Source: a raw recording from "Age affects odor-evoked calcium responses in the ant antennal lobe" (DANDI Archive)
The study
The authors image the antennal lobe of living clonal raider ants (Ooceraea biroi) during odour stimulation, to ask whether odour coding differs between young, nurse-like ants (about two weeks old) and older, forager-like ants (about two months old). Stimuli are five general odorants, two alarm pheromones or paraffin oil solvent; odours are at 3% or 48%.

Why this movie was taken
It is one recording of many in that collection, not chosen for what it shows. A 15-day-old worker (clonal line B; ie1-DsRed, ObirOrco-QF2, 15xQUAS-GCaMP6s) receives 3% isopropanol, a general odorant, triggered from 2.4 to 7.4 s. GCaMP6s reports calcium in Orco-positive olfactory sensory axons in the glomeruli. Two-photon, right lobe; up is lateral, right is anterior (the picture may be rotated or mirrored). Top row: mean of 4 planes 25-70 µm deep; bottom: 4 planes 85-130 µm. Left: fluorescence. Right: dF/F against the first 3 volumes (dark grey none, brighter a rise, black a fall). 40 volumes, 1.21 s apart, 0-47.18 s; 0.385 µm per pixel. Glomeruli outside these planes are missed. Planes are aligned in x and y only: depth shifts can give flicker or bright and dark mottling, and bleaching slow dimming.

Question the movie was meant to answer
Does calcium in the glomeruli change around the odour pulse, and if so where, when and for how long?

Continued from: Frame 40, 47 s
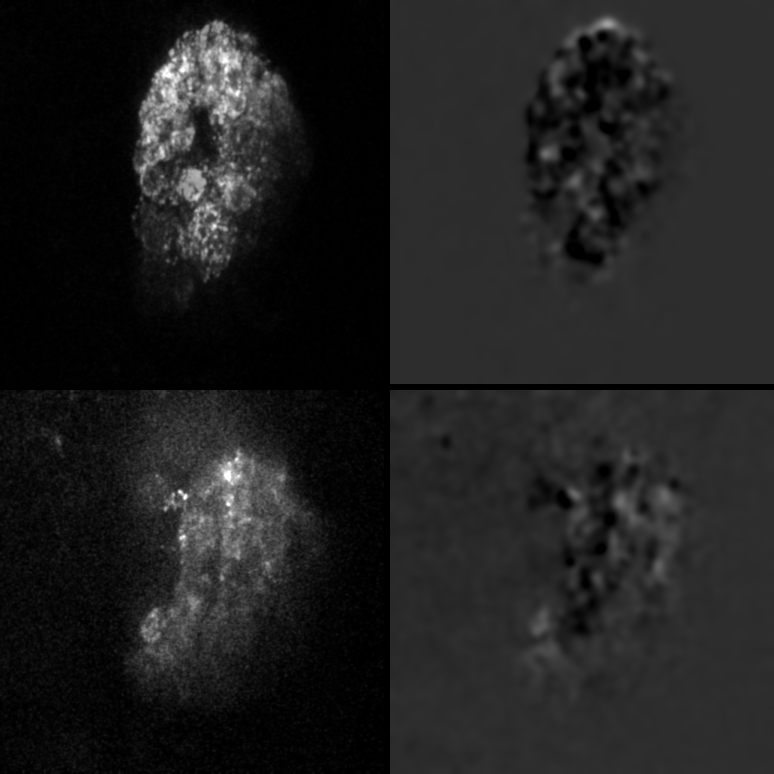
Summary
Olfactory sensory neurons sharing a receptor send their axons to one glomerulus. When isopropanol opens their receptor-Orco channels, spikes bring calcium into those terminals and brighten GCaMP6s. At 0 s the terminals showed resting calcium, with ring-shaped glomeruli around a dark, probably axon-poor core. By 5 s the lateral superficial glomeruli began to brighten; they peaked about 22% above baseline at 6 s and were back to baseline by about 13 to 15 s. One superficial posterior-medial, glomerulus-sized patch rose to nearly 50% by 8 s, held above 40% until 17 s and reached baseline by 34 s. The deep lobe rose from about 6 s, most steeply between 8 and 10 s, and peaked near 12 s, when a lateral spot had almost doubled, the anterior flank was up nearly 60% and the posterior-medial region about 50%. It then faded in place, with a time constant near 18 s at its most active sites, leaving a small residue at 47 s. Small depth shifts mottled the picture throughout, and slow bleaching probably lowered the superficial lobe by about 10%.

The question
Yes, calcium very probably changes around the pulse, in three places with three time courses: lateral superficial (about 5 to 13 s), superficial posterior-medial (6 to about 33 s) and deep lateral, anterior and posterior-medial (about 6 s to beyond 30 s, peaking after the valve closed). Three things favour calcium over movement. A second 3% isopropanol recording from this ant repeats the lateral superficial and deep time courses closely, with a similar map, and the patch more weakly; 3-hexanone drives the deep regions much harder in the same ant. The superficial glomeruli keep their outlines while the deep signal doubles. And displacement is largest at 42 to 46 s, when the deep rise has gone. Fine mottling and the steady rise beside the deep puncta are better explained by displacement. Limits remain. No solvent trial was available, so airflow or another shared component of the puff is not excluded. Two other young ants given isopropanol showed no comparable deep rise around the pulse, and one of them brightened in the deep lobe only after about 35 s, so similar signals may also arise without odour or through larger movement.

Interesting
1. The lateral superficial glomeruli respond briefly, whereas the deep lobe peaks nearly five seconds after the valve closes and takes tens of seconds to recover. Receptor neurons may differ in adaptation or calcium clearance, or residual odour may favour the more sensitive ones; in Drosophila, sensory axons can also respond beyond the stimulus (PMC5960692). I am fairly sure of the timing, unsure of the cause. Pulses of several lengths with the odour measured at the antenna, plus solvent trials, would separate these.

2. Glomeruli differ in how axons fill them: many posterior ones are rings, the one medial to the core is filled, and its more medial neighbour is coarsely punctate. This could reflect different terminal architecture between receptor types. I am fairly sure of the appearance, less of the cause, since the plane of section matters. High-resolution stacks with synaptic and projection-neuron labels could test it.

3. Small puncta stay bright at the deep posterior-lateral edge, beside a dim round structure. The rise next to them steps up at about 3.6 s and does not decay with the response, so it is probably displacement. The puncta could be axonal swellings or terminals with high resting calcium or more indicator. I am sure they persist, unsure what they are. A calcium-independent label and tracing of single axons would help.

